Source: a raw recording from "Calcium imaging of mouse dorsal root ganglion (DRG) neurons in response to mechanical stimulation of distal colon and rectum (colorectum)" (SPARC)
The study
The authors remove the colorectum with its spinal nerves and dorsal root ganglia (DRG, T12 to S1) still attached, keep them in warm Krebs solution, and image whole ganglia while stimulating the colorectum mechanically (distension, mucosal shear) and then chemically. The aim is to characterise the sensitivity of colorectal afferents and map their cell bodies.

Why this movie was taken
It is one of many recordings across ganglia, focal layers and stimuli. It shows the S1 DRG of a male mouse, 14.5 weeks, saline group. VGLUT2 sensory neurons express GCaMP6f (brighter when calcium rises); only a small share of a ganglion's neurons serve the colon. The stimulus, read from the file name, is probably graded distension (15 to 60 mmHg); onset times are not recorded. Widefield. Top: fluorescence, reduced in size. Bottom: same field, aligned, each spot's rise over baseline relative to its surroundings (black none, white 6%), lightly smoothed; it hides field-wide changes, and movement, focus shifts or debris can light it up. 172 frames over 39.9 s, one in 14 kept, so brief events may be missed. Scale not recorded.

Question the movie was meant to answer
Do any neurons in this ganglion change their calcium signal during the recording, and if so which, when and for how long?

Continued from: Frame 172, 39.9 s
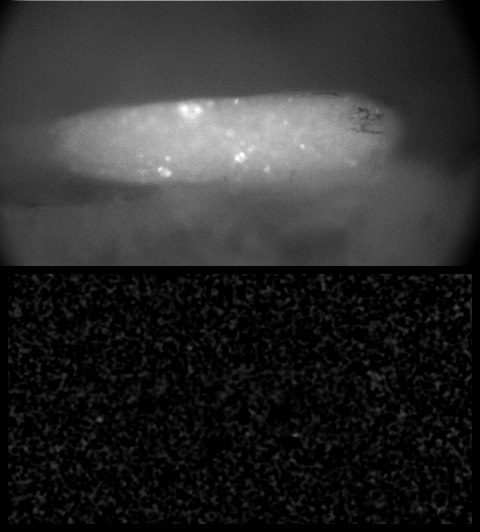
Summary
The S1 ganglion holds sensory neuron somata, each sending signals from peripheral endings to the spinal cord. Spikes invading a soma probably open calcium channels, and GCaMP6f reports the calcium until pumps and mitochondria remove it. Most neurons showed no local rise, while four changed clearly and a fifth probably.

The ganglion itself gives a likely stimulus clock. It jolted at about 3.7 and 10.0 s and was displaced from 16.5 to 21.4 and 23.0 to 28.0 s, more with each step. In similar published work the steps were 15, 30, 45 and 60 mmHg for 5 s each (PMC6513768), so these movements are probably the four distension steps. An episodic neuron beside the mid-ganglion cluster was raised at 0.0 s and reloaded around every step. A tip neuron stayed silent at the first and loaded for about five seconds at each later one. Its partner rose weakly near 4.4 s and strongly at 10.3 s, then faded slowly. A neuron between them responded strongly only at the last step. All were quiet by about 31 s, before a small load in the tip neuron at 38.5 to 39.9 s.

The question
Yes: at least four neurons changed. Colorectal input is likely but not confirmed, because pressure was not recorded.

- Episodic neuron: raised at 0.0 to 2.3, 3.3 to 7.5, 11.0 to 14.2 (two peaks), 17.3 to 19.1 and 23.6 to 29.9 s.
- Tip neuron: 10.3 to about 16, 16.6 to 22.6, about 23.1 to 29.4 and weakly at 38.5 to 39.9 s.
- Partner: weakly at 4.4 to 5.4 and 6.1 to 7.0 s, then 10.3 to about 31 s, with a low near 22 s.
- Neuron between them: 24.0 to 27.5 s in two bursts, with faint, brief rises at 7.2 and 10.5 s.
- Probable fifth neuron beside the cluster: 26.8 to 29 s, weak.

The frames at 15.2, 25.0 and 28.2 s show these cells best. The marginal source was not a neuron: a drifting dark fleck came to rest there by about 13 s, which made the earlier, unshaded tissue look raised. Skipped frames, the display limit and the missing pressure record leave brief events, peak size and thresholds unresolved.

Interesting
1. The tip neuron fires for about the length of each held step and clears quickly, while its partner, with the same strong onset, fades over some twenty seconds. They may be different afferent classes, or differ in calcium buffering. The contrast is clear, its cause uncertain. Electrically evoked spike trains of known rate would separate firing pattern from clearance.

2. Recruitment grows with the steps: the episodic cell and, weakly, the partner at the first, the tip cell from the second, and the neuron between them strongly only at the last. That order would suit graded thresholds. Movement artefact cannot explain it, because signals keep changing while the tissue is held still. Confidence is moderate; repeated steps in random order, with pressure recorded, would test it. The same four places also lit up in a shear recording of this ganglion, which strengthens the case for gut input.

3. The episodic neuron usually lags the ganglion's movement by 0.5 to 1 s and stops before the step ends, yet it was raised before the first step. It may combine spontaneous firing with a phasic response, or follow gut-wall contraction set off by distension. Confidence is low. Relaxing the muscle or cutting the nerve would test it. Coupling through satellite glia is known mainly from inflamed or obstructed gut (PMC4602093), and is a less likely explanation in this saline animal.

